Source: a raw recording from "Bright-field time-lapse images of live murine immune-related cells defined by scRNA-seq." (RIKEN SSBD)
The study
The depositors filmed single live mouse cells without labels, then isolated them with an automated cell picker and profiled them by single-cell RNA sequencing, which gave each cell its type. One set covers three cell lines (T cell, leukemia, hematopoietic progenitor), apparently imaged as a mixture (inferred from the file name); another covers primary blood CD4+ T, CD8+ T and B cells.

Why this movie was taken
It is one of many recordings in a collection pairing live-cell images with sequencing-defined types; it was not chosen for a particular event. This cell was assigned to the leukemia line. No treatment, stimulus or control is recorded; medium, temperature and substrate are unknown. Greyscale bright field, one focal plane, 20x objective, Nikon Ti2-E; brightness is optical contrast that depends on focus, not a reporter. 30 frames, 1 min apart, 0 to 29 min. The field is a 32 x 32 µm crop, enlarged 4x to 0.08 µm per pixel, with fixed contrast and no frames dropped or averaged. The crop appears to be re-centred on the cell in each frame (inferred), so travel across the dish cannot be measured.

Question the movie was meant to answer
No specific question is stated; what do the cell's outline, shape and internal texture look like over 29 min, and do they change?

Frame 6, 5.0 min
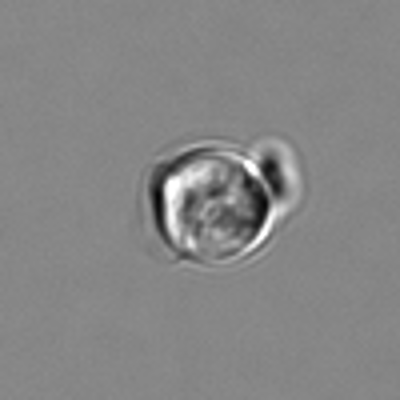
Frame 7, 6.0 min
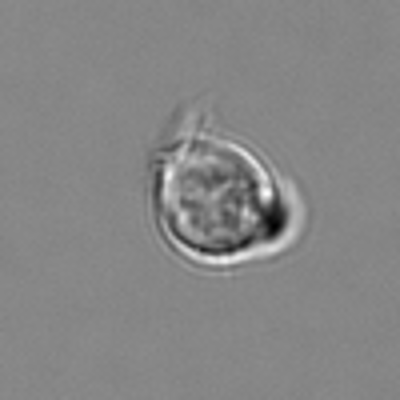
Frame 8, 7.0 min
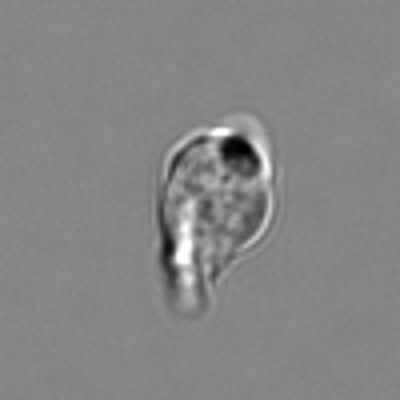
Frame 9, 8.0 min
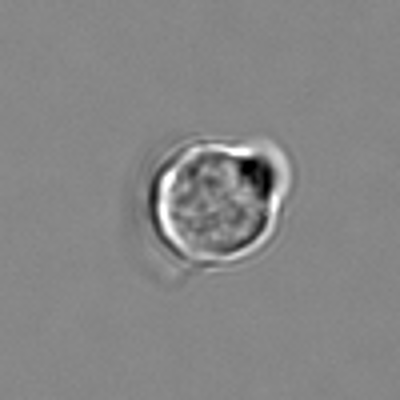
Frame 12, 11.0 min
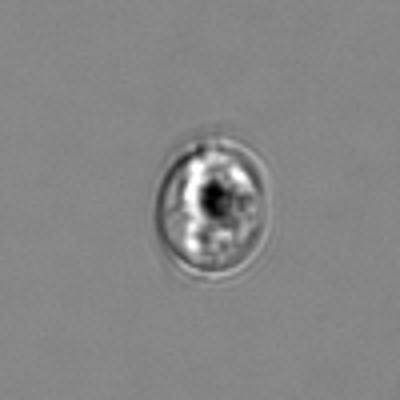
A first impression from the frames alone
Cell appears to stand up, swivel, tip end over end and lie down again. Frames show the bright outer halo weakening or inverting and the projected area falling. In the same minutes the tail swings to and fro by tens of degrees per minute, crosses the body at 11-12 min, and reappears at 13 min about 150° away, in line with a dense patch that crossed in the same direction. The halo, the large area and a stable axis all return together by 14 min. A loosely held cell pivoting on a small contact explains these together; focus drift could remove the halo but could not carry the tail to the other side. This would be a way to reverse the axis without rebuilding polarity. The three-dimensional motion is inferred from one focal plane.

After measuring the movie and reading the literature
Leukemia cell appears to tip and reverse its tail
In 2 of 4 mouse leukemia cells examined, once each, the dense tail passed across the middle of the cell and came out on nearly the opposite side within a few minutes while the cell's outline lost its bright halo, as if the cell had tipped up and over.

Two of four leukemia cells examined, once each, show the dense tail (uropod) crossing the cell's centre and emerging nearly opposite while the outline's halo inverts. What could not be tested comes first: there is no z-stack, no neighbour in the crop, no tail label and no known defocus series, and re-centring hides whether the tail stayed put. Tipping is therefore an inference.

In the main movie the tail swings between -22 and 65 degrees from 5 to 10 min. The dark patch is 0.7 um from the centre at 11 min, upper left at 12, at the left edge at 13 and protruding at lower left at 14, a change of about 158 degrees from 10 to 13 min. Mean rim contrast falls to -11 at 12 min and is +23 at 14; mask area goes from 89 to 153 um2, partly because the halo returns.

Focus drift could remove the halo but not move the tail. In the main movie the tail-side rim exceeds the opposite rim by 36 to 60 grey levels at 5-10 min; the maximum in all 60 frames of two other leukemia cells is 24. This suggests ends at different heights. Three results weaken it: the far rim is already negative at 4 min, a body-only gradient overlaps with lying cells, and in plate8_31 the asymmetry at 9 min equals that at 0 min. A thin lobe and a thick body may also respond differently to one focus shift.

Plate8_31 repeats the sequence: tail to lower right at 7 min, over the body with an inverted rim at 10 min, upper left at 11 min, about 173 degrees away. Plate3_5 also turns about 170 degrees, but slowly and with its halo intact. Plate8_3, a progenitor and an untyped cell show no rim inversion. In the untyped cell the lobe alone changes contrast, so a lobe sliding over a flat body is a live rival.

I put tilting at about 0.75 and standing on the tail at about 0.5. Rebuilding the tail is less likely, since a patch of steady contrast is seen at intermediate positions, but its identity was not tracked. Display scaling, saturation or spliced frames would not make the tail cross; cropping could hide travel or a current.

The record reports no event and no paper was found. The nearest paper opened describes Dictyostelium held only by the tail and waving; neutrophils U-turn without repolarizing. What remains new is the tip-over to a nearly opposite axis in leukemia cells, on two events. Mechanism and function are untested.

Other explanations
1. Focus drift or autofocus error alone: about 0.05. For: defocus removes halos; a thin lobe and thick body may respond differently to one shift. Against: it cannot move the tail across; reversal and inversion coincide in two cells. Plate-mates show no dip in the same minutes (plate4_22 rim 20-28 at 5-13 min; plate8_3 21-28 at 8-10 min), but simultaneous recording is unknown.
2. Old tail dissolves and a new one forms opposite: about 0.1. For: 1-min sampling, no texture tracking; in plate8_31 the lobe goes from over the centre to fully opposite in one step. Against: steady patch contrast at intermediate positions in the main movie, no tailless or two-tailed frame.
3. The tail lobe slides over a body that stays flat: about 0.1. For: the body is near-spherical; in plate13_59 a lobe changes contrast with the body halo kept. Against: here the body rim itself inverts and the front projection is lost.
Causes within the tilting explanation, all untested: passive toppling or a current; brief detachment; the front folding back over the tail.

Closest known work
Nearest, opened: PMC3212573 (passages). Dictyostelium cells appear attached only by the tail, with the rest free in suspension, sometimes waving right and left; 5-10% of wild type, 83% of talinB-null; some detach and swim. Same: tail-held, body off the surface, swinging. Differs: amoeba, and no tipping to a reversed axis in the passages read. Left as new: the near-opposite landing, and leukemia cells.
PMC8595366 (opened, passages): polarized neutrophils often U-turn with the original front instead of repolarizing. Same: reversal keeping polarity. Differs: steering, no tipping.
PMC2808253 (opened, passages): T-cell tails stay attached while the body moves on after ROCK inhibition; drug-treated.
PMC9763939 (opened, passages): usually non-adherent leukemic B cells with uropods, confined under agarose; no tipping in the passages.
PMC7349263, PMC3428288, PMC3826749 (opened by keyword): no match found. PMC7010256, PMC3619129, PMC3757496: abstracts or openings only.

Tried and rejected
The automatic darkest-point tracker failed at 5 min in the main movie and at 3, 4, 8, 14 and 25-27 min in plate8_31, and at 17 min in plate3_5; a check reruns the rim test with angles set by eye there. The a check values for those frames (for example plate8_31 at 8 min, tail side +11, far side +31) used a wrong axis and are discarded; the corrected far side is -1. A body-only rim gradient was tried as a stricter tilt test and was not decisive. Texture tracking and crop-motion recovery failed (near-zero correlations).

